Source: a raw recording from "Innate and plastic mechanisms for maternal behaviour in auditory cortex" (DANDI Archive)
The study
Pups away from the nest emit ultrasonic distress calls, and virgin female mice can learn to retrieve them while co-housed with a mother and litter. The authors imaged calcium in excitatory or inhibitory neurons of female auditory cortex during tones, pup calls and calls made faster or slower, to ask how much call sensitivity is innate and how experience and oxytocin shape it.

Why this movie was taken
It is one of many recordings across animals and co-housing stages, here the baseline of a pup-naive virgin (C57BL/6). Calls morphed in inter-syllable interval were played; the session name suggests calls j1a (listed as non-prototypical) and 61f (prototypical), but this is unsure and sound times are not stored. One grey panel: in vivo two-photon imaging of a calcium indicator (type not recorded) in inhibitory neurons; brighter means more calcium, which rises with firing. About 3.9 frames/s, 58 s, cut from raw frames 341-574 of 820. A 7-frame (1.8 s) running mean and spatial smoothing blur brief events; remaining grain is photon noise. No motion or bleaching correction; fixed contrast; orientation and scale unknown.

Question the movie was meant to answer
Do inhibitory neurons in a pup-naive female's auditory cortex respond to pup calls, and does the response depend on call tempo?

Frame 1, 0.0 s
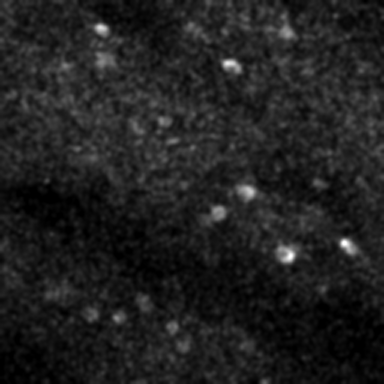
Inhibitory interneurons, a sparse minority of cortical cells, are the labelled population here in the auditory cortex of a virgin female with no pup experience. In auditory cortex generally, sound reaches them through thalamic and local excitatory input; spikes open voltage-gated calcium channels, and the GABA they release limits how strongly and how long neighbouring excitatory cells fire. Because fast and slow inhibition shape how a circuit follows repeated syllables, these cells could help set its preference for call tempo. The experiment asks whether they already respond to pup calls, and whether altered syllable spacing changes that response.

About fifteen somata stand out, widely scattered as expected for interneurons. One of the brightest has a lit rim around a dimmer centre, consistent with an indicator kept out of the nucleus, and so with a healthy cell. Between somata, the diffuse haze probably comes from interneuron dendrites and axons plus out-of-focus cells; in the close-up it surrounds a few faint, probably quiet or slightly out-of-plane somata. The dark diagonal band may be the shadow of a surface vessel. One frame cannot separate high calcium from high indicator expression, so the bright cells are not yet evidence of firing; this is the reference for later changes.

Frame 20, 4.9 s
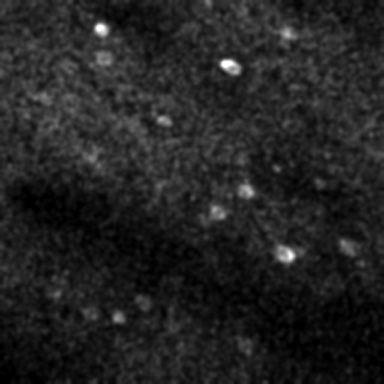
The interneurons are not acting in unison: one cell's calcium falls while others' rises. The bright cell nearest the right edge dims over about 2.5 s and then stays low as its neighbours remain visible, so part of its initial brightness was probably calcium left by recent firing. Such a decline fits spiking that slows or stops while pumps and exchangers clear calcium, stretched by indicator unbinding and the running average. Meanwhile, the two brightest cells in the upper half brighten, most clearly by 4.9 s, as does the haze around the upper-left cells. That haze may reflect shared input reaching many fine processes, but its rise is only just appearing.

Two faint cells near the lower edge also fade nearly out of view. Because somata hold their lateral positions, sideways movement explains little, but a slight focus shift could contribute to these opposite changes. Without sound times, none can be called a call response.

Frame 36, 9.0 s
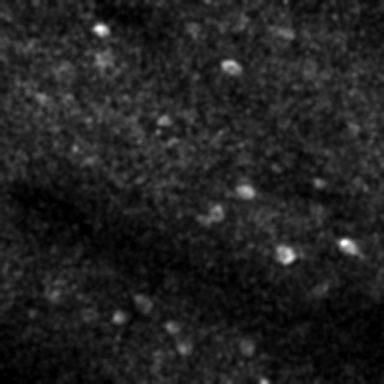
The upper-half interneurons and their fibres go through a strong shared bout of calcium, which the slight rise at 4.9 s had only begun. The upper-left haze gains almost half over its level at 3 s, peaks near 6.1–7.2 s and is nearly gone by 9.0 s; the right-hand neuropil follows more weakly. The brightest upper-left soma more than doubles over the same bout, reaching the display ceiling, and the upper-middle soma crests with it. The small cell beside the haze peaks later, near 7.2–7.7 s, then drops by 9.0 s. Calcium entering many dendrites and axons under common drive would give this pattern, and clearance would give the fall.

The imaged slice probably also shifts in depth and returns. As the haze ebbs, the right-edge cell brightens again, two faint cells near the lower edge reappear and other small somata emerge while several outlines change. This weakens the earlier reading that the right-edge cell had stopped spiking. Yet the cells hold their lateral positions closely, and a depth change would not readily lift such a broad stretch of neuropil. An arousal or movement bout could cause both, and neither can yet be tied to a call.

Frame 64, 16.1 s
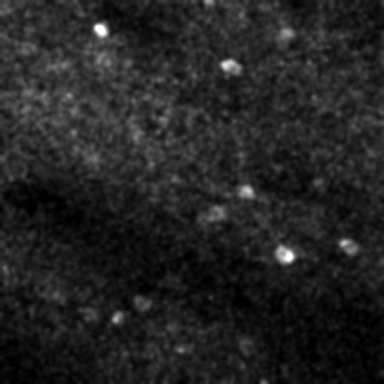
The upper-left interneurons and their surrounding processes probably receive a fresh bout of shared input at the end of this interval. The brightest soma gains signal from about 14.8 s, and the haze around it climbs from the same moment to be clearly up by 16.1 s, about ten seconds after the first bout began. Calcium entering many dendrites and axons, some perhaps out of focus, would produce such a diffuse rise.

A smaller event comes first: near 11.3–11.8 s the upper-middle cell, the top-right cell and the small cell at the haze's edge brighten together, while the right-hand neuropil rises slightly and the upper-left haze hardly changes. Brief common drive could do this, or refocusing.

Depth movement still contributes. The right-edge cell and the faint lower cells weaken around 11.3 s, recover by about 13.8 s, and weaken again by 16.1 s, extending the earlier group pattern. However, the 11.3 s dip brought almost no upper-left haze, so focus alone explains the late rise less well. Arousal or body movement could cause both, and nothing yet ties either to a call.

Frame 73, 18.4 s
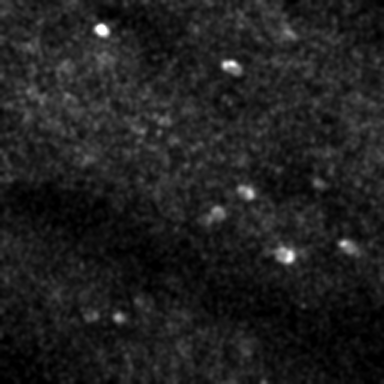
The shared rise in the upper-left processes is ending: the haze holds until about 17 s, then fades gradually through 18.4 s. That pace fits input subsiding while pumps and exchangers clear calcium from many fine dendrites and axons, with indicator unbinding and the running average slowing the apparent decline. The brightest soma above the haze stays bright, so its signal does not simply follow the surrounding processes; it may still be firing, express much indicator, or be too near the display ceiling to show a fall.

Depth movement remains a rival explanation. Near the lower edge, one faint soma fades while its left-hand neighbour sharpens, and a small soma above the right-edge cell emerges as that cell narrows. Such an exchange suggests the plane is tilting or drifting, so these cells' changes are poor evidence of firing, and drift could also remove some haze.

The haze has now risen and fallen twice, but without sound times the bouts could equally reflect arousal or calls.

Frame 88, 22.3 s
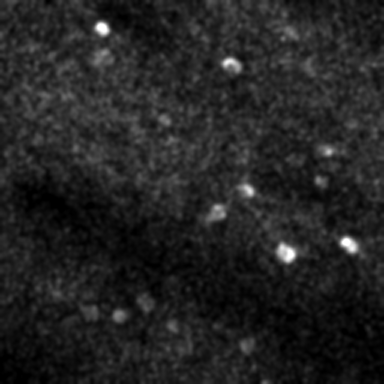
The imaged plane probably shifts again, and this explains most of the cells that appear late in the interval. From about 21.0 to 22.3 s the lower somata become rounder and clearer, and the bright upper-middle cell takes on a lit rim around a darker centre, as if the plane now cuts through its nucleus. The whole set of somata also moves slightly in one direction.

Calcium probably contributes too. From about 21.0 s the haze of interneuron fibres begins to rise again, by roughly a fifth by 22.3 s, and this time about as strongly in the right-hand neuropil as in the upper left. Such a broad rise suggests shared input, coming about six seconds after the previous bout began.

The right-edge interneuron brightens steeply from about 20.5 s, before a small soma above it emerges at 21.5 s; staggered spike bouts could do this, though tilt could too. The brightest upper-left soma dims until about 20.5–21.0 s, then recovers, so its earlier steady brightness was not simply fixed expression or display saturation. Neither change can be tied to a call.

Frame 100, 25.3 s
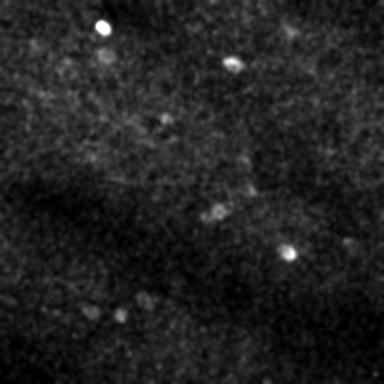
The imaged plane is probably slipping through the tissue again, most strongly on the right, so the loss of cells there is weak evidence that these interneurons fell silent. The right-edge cell dims steeply by 23.8 s as two small somata above it fade, and all three are almost gone by 25.3 s. A soma nearer the centre holds until about 24.3 s, then shrinks to a remnant. Meanwhile its neighbour gains a clearer rim, thin processes emerge in the upper-left neuropil, and the remaining somata shift slightly in one direction. Lower calcium could contribute, but would not by itself expose new structures. The shared loss weakens my earlier suggestion of staggered spike bouts in the right-edge cell and the soma above it.

The fibres' third bout is modest: their haze crests near 23.0–23.6 s in both halves of the upper neuropil, then eases only slightly. Two distant cells, one central in the upper half and one near the lower edge, brighten to about 23.8–24.3 s and then fade, just after that crest. Shared input would explain the timing, though passage through focus remains possible. No call response can be assigned.

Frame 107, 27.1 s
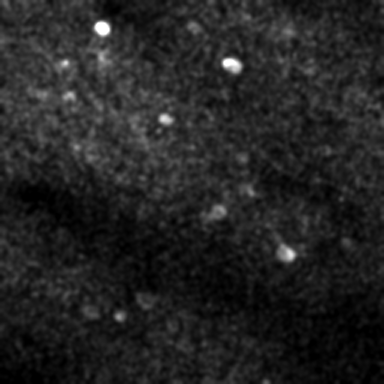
The upper-left interneuron fibres are in another clear bout of shared input, while the imaged plane slips in depth. Their haze rises from about 25.3 s to a crest near 27 s, as high as the bout at 16–17 s and again about ten seconds after it, whereas the right-hand neuropil does not follow. The upper-middle soma brightens steeply with it, to the strongest level yet, and the small soma right of the haze rises strongly from about 26.1 s. Spike-driven calcium entry under common drive would link fibres and somata in this way.

Reslicing still explains part of the scene. Between about 26.1 and 26.6 s, two small upper-left spots sharpen, either small somata or slices through cell edges or dendrites, and a faint soma emerges near the top. The round soma below the brightest cell breaks into an irregular, branched shape, and by 27.1 s the bright lower-right interneuron shows a short process, probably a proximal dendrite. Calcium alone would not redraw these outlines, and the small soma also becomes more compact, so focus may add to its gain. The right-edge group remains nearly absent, so the plane has not simply returned to its earlier position.

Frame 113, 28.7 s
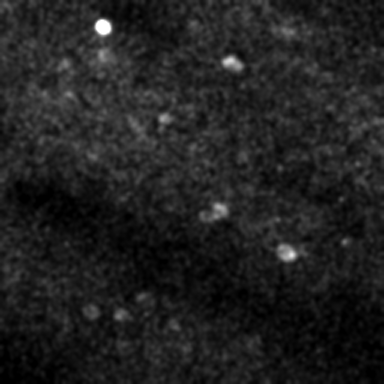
The upper-left bout is ending, while the imaged plane is probably sliding back from the depth it reached near 26.6 s. The haze falls from about 27.6 s and is clearly lower by 28.7 s, and the upper-middle cell dims with it while keeping its outline, so falling calcium is plausible in both. The small soma right of the haze stays bright until about 27.6 s, then also fades, as clearance after a burst would produce.

Reslicing accounts for other changes. The two small upper-left spots and the faint soma near the top weaken together. The irregular cell below centre resolves by 28.7 s into what look like two touching somata with lit rims, so its earlier branched outline was probably partly a second cell. The bright lower-right interneuron loses its short process and regains a rim, while the somata again shift slightly in one direction. Because the small soma's fall also tracks these spots, defocus may share in it. A faint oblique strand beside it, probably a dendrite, persists. The brightest upper-left soma stays at the display ceiling, so its calcium need not follow the fibres.

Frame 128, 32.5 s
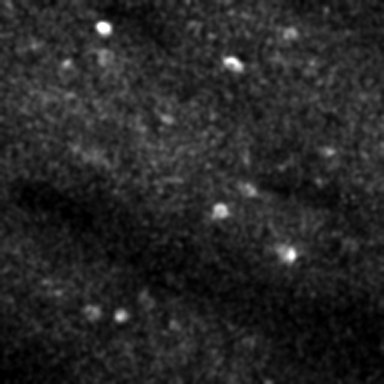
The imaged plane probably keeps drifting, this time to a new depth, so much of the turnover among interneurons reflects which cells are being sliced. In the touching pair below centre, the left soma is lost by about 31.2 s while the right one keeps its rim. A soma just beyond it appears at 30.0 s and persists, and the top-right soma becomes compact by 30.7 s, as the field shifts. The oblique strand breaks into spots near 30.7 s, making my dendrite identification less secure.

Calcium is a better candidate late on: the upper-middle cell, the remaining below-centre soma and one lower soma brighten between about 31.2 and 32.5 s, while the lower soma's right-hand neighbours fade. The interneuron fibres rise with them, their haze gaining modestly in both the upper-left and right-hand neuropil from about 31 s. That breadth, and its arrival about ten seconds after the broad rise that began near 21 s, favour overlapping spike bouts driven by shared input. However, the upper-middle cell also becomes more crescent-shaped, so refocusing may contribute. Without sound times, this cannot be called a response to calls.

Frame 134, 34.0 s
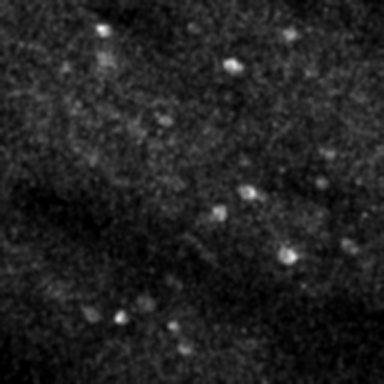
The brightest upper-left interneuron loses about a third of its signal between 32.8 and 33.8 s, coming off the display ceiling where it had stayed for some ten seconds. An end to sustained firing would do this, but the imaged plane also slips, and cells near the right edge return as it fades, so a tilt of the plane may explain much of the fall.

From about 33.3 s, two small lower somata emerge and a third, beside the bright lower cell, fills out. A cell near the right edge and a small soma above it return faintly, probably members of the group lost by 25.3 s. A thin oblique process, probably a dendrite, surfaces below centre, and the somata shift slightly together.

The fibres' broad rise crests near 32.8 s and declines by 34.0 s. The upper-middle and below-centre somata dim over the same time, as shared input subsiding would produce. The upper-middle crescent also fills into an oval, however, and the other cell loses its clean rim, so defocus contributes. The soma just beyond that cell brightens steadily from about 33.0 s and could be firing, but it also gains a short process, so focus may explain it.

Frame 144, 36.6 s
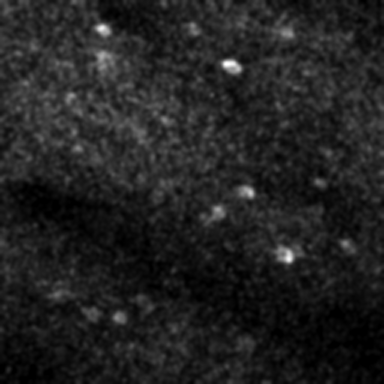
The upper-left neuropil, the mesh of interneuron dendrites and axons, probably enters another bout of shared input. Its haze is low until 34.8 s, starts to rise at 35.3 s, and is broadly stronger from 35.8 through 36.6 s, while the right-hand neuropil does not rise. The upper-left bouts have now begun near 4, 14.5, 25 and 35 s, an almost even ten-second spacing that suggests something repeating, such as a scheduled sound or a movement it triggers, more than wandering arousal. The upper-middle cell brightens by about a third and a soma near the top emerges as the haze climbs, which fits common drive.

Many other somata dim meanwhile, so this is not a general brightening, and the plane is moving too. The two small lower somata fade from 34.6 s and are nearly lost by 35.8 s, the left-hand partner below centre partly returns, and the cell beyond it loses its short process. The bright lower-right interneuron regains an uneven rim, and small spots sharpen within the haze. The haze may therefore partly come from a more process-rich depth. Regular timing alone cannot show that calls are the cause.

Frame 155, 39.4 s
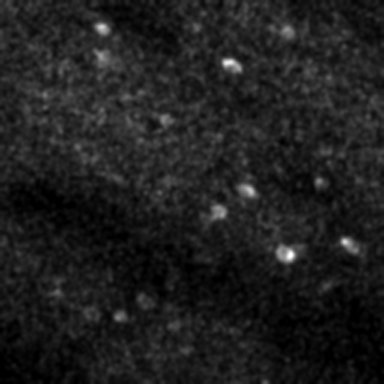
The latest haze wave is subsiding in the upper-left neuropil, but the imaged plane is moving as well, so fading input is only part of the explanation. The haze declines gradually from about 37.1 s and is clearly lower by 39.4 s, a pace that fits calcium clearance from many fine processes, slowed by indicator unbinding and the running average. The soma near the top fades with it. Yet a compact dark gap opens beside the small soma at the haze's edge from about 37.9 s, probably an unlabelled cell body or a capillary in cross-section. Falling calcium would not carve out such a gap. A thin oblique strand, perhaps a dendrite, also emerges below the haze.

Several somata look newly sliced: the upper-middle cell returns to a crescent, two faint lower somata show dim centres, and the left partner below centre fades again. The right-edge interneuron brightens steadily from about 37.6 s against the falling haze and could be firing, but it also elongates as a faint structure surfaces below it, so focus may suffice. No call response can be assigned.

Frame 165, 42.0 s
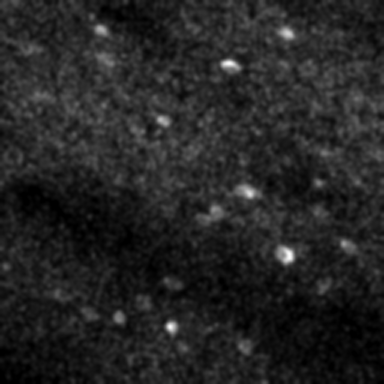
The interneuron fibres in the upper half of the cortex probably begin another bout of shared input, a broad one. Their haze is low around 39.9–40.2 s, then climbs from about 41.0 s, reaching the right-hand neuropil at least as strongly as the upper-left area. This follows the similarly broad rises that began near 21 and 31 s by about ten seconds, so it seems to belong to a second repeating series. The small soma beside the upper-left gap more than doubles between 38.9 and 41.0 s, just ahead of the haze, and the top-right soma brightens with it.

The plane is moving too. From 41.2 s, a soma emerges above the lower group and another to its lower right, the left partner below centre returns, and the cell beyond that pair gains short processes, probably proximal dendrites. The right-edge cell dims from 39.9 s during this turnover, weakening my suggestion that its rise was firing.

The best firing candidate is one lower soma, barely visible until 40.2 s, that brightens several-fold to 42.0 s while its left-hand neighbours change little. A spike burst fits, though it also becomes compact, so focus may contribute. No call response can be assigned.

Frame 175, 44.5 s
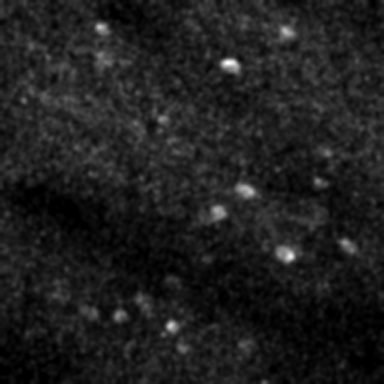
The broad bout of shared input to the upper interneuron fibres is probably ending. Their haze stays high until about 43.0 s, then falls, with the right-hand neuropil clearly dimmer by 44.5 s. That pace fits calcium clearance from many fine dendrites and axons, slowed by indicator unbinding and the running average.

The lower soma that rose steeply before 42.0 s peaks near 43.0 s, then loses almost half its signal by 44.5 s while keeping its compact shape and position. A brief spike burst being cleared therefore remains plausible, and its overlap with the haze permits shared drive. At least three of its neighbours crest with it near 43.0–43.5 s and fade together, which could be that drive or a pass through focus. But they had been about as bright near 8 and 13 s, when this soma reached only a third of its present level, so focus alone would not easily produce its peak.

The plane still moves. The right partner below centre strengthens as its left partner fades, the cell beyond them becomes a smoother oval without its short processes, and faint strands, probably dendrites, surface to their right from 43.8 s. No call response can be assigned.

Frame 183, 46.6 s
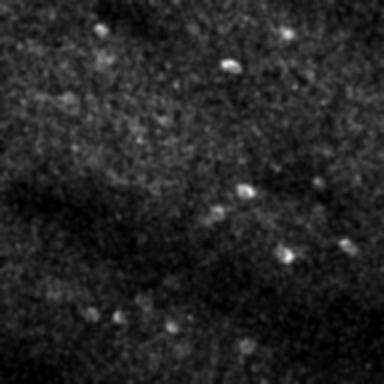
The upper-left interneuron fibres enter another bout of input, and the imaged plane probably moves to a process-rich depth as it happens. Their haze strengthens by about a fifth from 45.1 s to 46.6 s, with a smaller gain in the right-hand neuropil. Its size matches the bout at 35 s and its start falls on the same ten-second rhythm, so repeated drive is more likely than chance movement, although the movement could itself recur with that rhythm. Over the same interval the dark gap beside the small soma breaks up and fills in, that soma becomes fainter and more diffuse, and by 46.3 s a thin strand, perhaps a dendrite, surfaces along the haze's lower border. Calcium alone would not redraw these structures.

Other interneurons also look newly sliced: the left partner below centre returns as the right one dims, the bright lower-right cell regains an uneven rim, and the rightmost lower soma becomes rounder with a dim centre. The lower soma that peaked near 43 s keeps dimming, as calcium clearance would produce, but its small neighbour just below blurs away too, so defocus may share in its decline.

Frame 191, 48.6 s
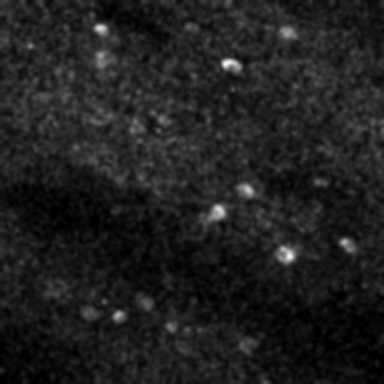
The bout in the upper-left fibres subsides as the imaged plane slides back from the process-rich depth it reached near 46.6 s. The haze falls gradually from about 47.4 to 48.6 s, a pace that suits calcium clearance, while the strand along its lower border disappears and the dark gap beside the small soma reopens. Clearance would lower the haze but would not restore that gap, so both processes probably act.

Other interneurons also look resliced. The lower-right cell's uneven rim closes into a ring around a dark centre, probably its nucleus, the upper-middle cell becomes a clear crescent, and the top-right soma dims and broadens. Below centre, the right partner gains well over half its signal from about 47.4 s while the left one hardly changes and the cell beyond them dims. A spike burst could drive that rise, and the left partner's steadiness favours it slightly, but the right one has brightened before as the plane moved, so refocusing remains likely. The lower soma that peaked near 43 s dims further, while its left-hand neighbours become rounder. No call response can be assigned.

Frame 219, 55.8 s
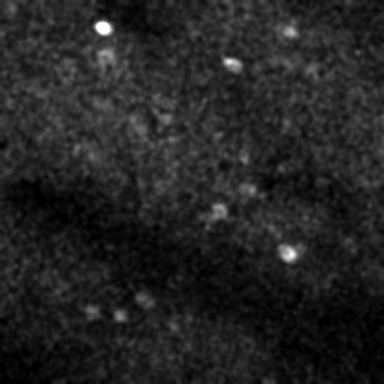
The brightest upper-left interneuron is the best candidate for firing here. Its soma stays fairly steady to about 52.2 s, brightens by 53.5 s, then climbs to the display ceiling by 54.5 s and holds through 55.8 s, while staying compact. Sustained spiking with calcium accumulating in the soma fits. It does not follow the nearby fibres, however: their haze, low at 50.9 s, crests modestly near 52.7–53.2 s and sinks again by 54.5 s, just as the soma climbs. That modest crest spans both upper neuropil areas and comes ten seconds after the broad bout that peaked near 43 s. A fresh rise begins at about 55.6 s, on the ten-second rhythm of the upper-left bouts.

The imaged plane also moves. The soma just beyond the below-centre pair dims from about 52.2 s, while the right-edge cell, the small soma above it and the rightmost lower soma are nearly lost between 53.5 and 55.8 s. The lower-right cell's dark centre partly fills, a spot emerges above centre, and the somata shift slightly together. Upper-left somatic gain with right-edge loss also occurred near 16 s, so a recurring tilt could explain much of this soma's rise. No call response can be assigned.

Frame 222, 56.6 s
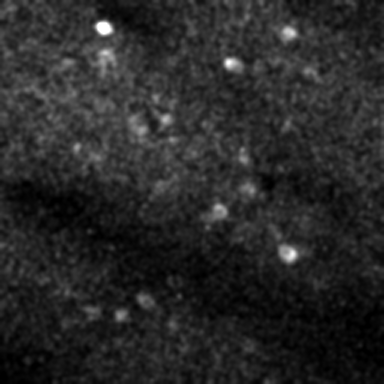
The interneuron fibres enter the strongest bout of shared input so far. From 55.8 to 56.6 s their haze rises steeply across the upper half, reaching about 40% above its level at 55.3 s in the upper left and about a fifth above it on the right, and it overtakes the first bout. The rise again falls on the ten-second rhythm. Calcium entering many dendrites and axons at once fits, and several somata rise with it: the top-right soma, the upper-middle soma, the small soma beside the dark gap and the soma below the brightest cell. The gap itself stays dark while its surroundings brighten, as an unlabelled cell body or a capillary should. That makes it look sharper without any change of focus.

Some reslicing continues. The soma below the brightest cell shows two short downward extensions, probably proximal dendrites, the lower-right cell loses its side lobe, and the leftmost lower soma flattens and fades. The right-edge cell is almost gone. The brightest upper-left interneuron stays at the display ceiling, where saturation would hide modest changes. The timing suggests a repeated drive, but whether this is a call or a movement is not shown.

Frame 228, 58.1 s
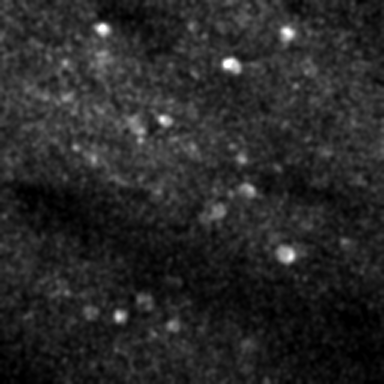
The strongest fibre bout crests near 57.1 s and is only beginning to ease by 58.1 s, while several interneuron somata climb behind it. The small soma beside the dark gap, the upper-middle soma, the top-right soma and one lower soma all brighten to 57.6–58.1 s, the top-right one to its highest level of the recording. Somatic calcium building up under shared input would do this, although several cells also become more compact, so refocusing may add.

The plane is probably tilting back as well. The brightest upper-left soma comes off the display ceiling from about 57.3 s and is smaller by 58.1 s, the soma below it loses its short extensions, the rightmost lower soma returns and a spot emerges toward the right edge. This reversal weakens the brightest cell's sustained rise as evidence of spiking.

The upper-left haze has thus risen about every 10.2 s, from near 4.1 to 55.3 s. That equals 40 frames, and other recordings in this study brighten at the same phase of a 40-frame cycle, so a scheduled event, probably sound or a movement it evokes, is likely to drive it. Sound times and motion correction would be needed to test calls or tempo.

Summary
Inhibitory interneurons receive thalamic and local excitation; spikes admit calcium, and the GABA they release limits neighbouring excitatory cells. About fifteen scattered somata are visible in this pup-naive female's auditory cortex, some with lit rims around dim centres, probably nuclei that exclude indicator. The clearest event is rhythmic: the haze of fine processes in the upper left begins to rise near 4.1, 14.3, 24.6, 34.8, 45.1 and 55.3 s, by roughly 10–40%, and crests one to two seconds later. A second, broader series crests near 23, 33, 43 and 53 s. Some somata join particular bouts, notably the upper-middle cell and, at first, the brightest upper-left cell, but no large soma follows every cycle. The imaged plane also moves. The right-edge cell dims by 4.9 s, is bright at 22.3 s, almost gone by 25.3 s, partly back by 34.0 s and nearly lost by 55.8 s, often as other somata change outline, so much somatic turnover probably reflects reslicing. The best single-cell event is one lower soma, which brightens from 40.2 s, peaks near 43 s at about three times its level when the same neighbours were visible earlier, then fades in place. The brightest soma's rise at 53.5–55.8 s is weakened by its reversal with apparent tilt.

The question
The movie alone does not show a call response, but it contains a signal timed like one. The ten-second spacing equals 40 frames, and five other recordings from this study, in three mice including this one, brighten on average at the same phase of a 40-frame cycle counted from their own first frame. Separate animals would not share that phase by chance, so the fibres are probably driven by a scheduled event in each trial. Calls are the obvious candidate. The schedule is inferred from frame numbers, however, and a sound-evoked movement or arousal, or a cue from the start of a trial, could do the same. In mice, sounds evoke small stereotyped body movements that predict sound-evoked activity in visual cortex (PMC9905016), and tones trigger whisking (PMC13326863). Slight sideways tissue movement does accompany the cycle here. The running mean hides true latency, and the call played in each cycle is unknown, so tempo dependence cannot be tested. Weak or variable somatic following is not evidence of insensitivity. Sound-aligned, motion-corrected trials are needed.

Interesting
1. The haze follows the cycle more reliably than the cell bodies do, and each cycle may hold two rises, one local and one broader about six seconds later. This could mean sound input reaching fine processes more than these somata, then a later, state-related wave. Confidence in the locking is moderate to high, in sound as its cause moderate, and in the second wave low. Image with a calcium-insensitive marker, log sound times, pupil and whisking, and include silent trials.

2. Upper-left somatic gain accompanies right-edge loss near 16 s and at 53.5–55.8 s, with partial reversal at 58.1 s. Recurring brain tilt, perhaps from body movement, is likeliest; opposed firing is possible. Axial shifts of several microns are known in behaving mice (PMC7318612). Confidence in tilt is moderate. Fast volumetric imaging with body video would separate them.

3. Two apparently touching somata below centre trade brightness (28.7–31.2 and 43–46 s). Focus probably explains this, but their closeness raises the question of coupling, since cortical interneurons can be joined by gap junctions, within and across classes (PMC5511827). Confidence in coupling is very low. Test with paired recordings and subtype labelling.

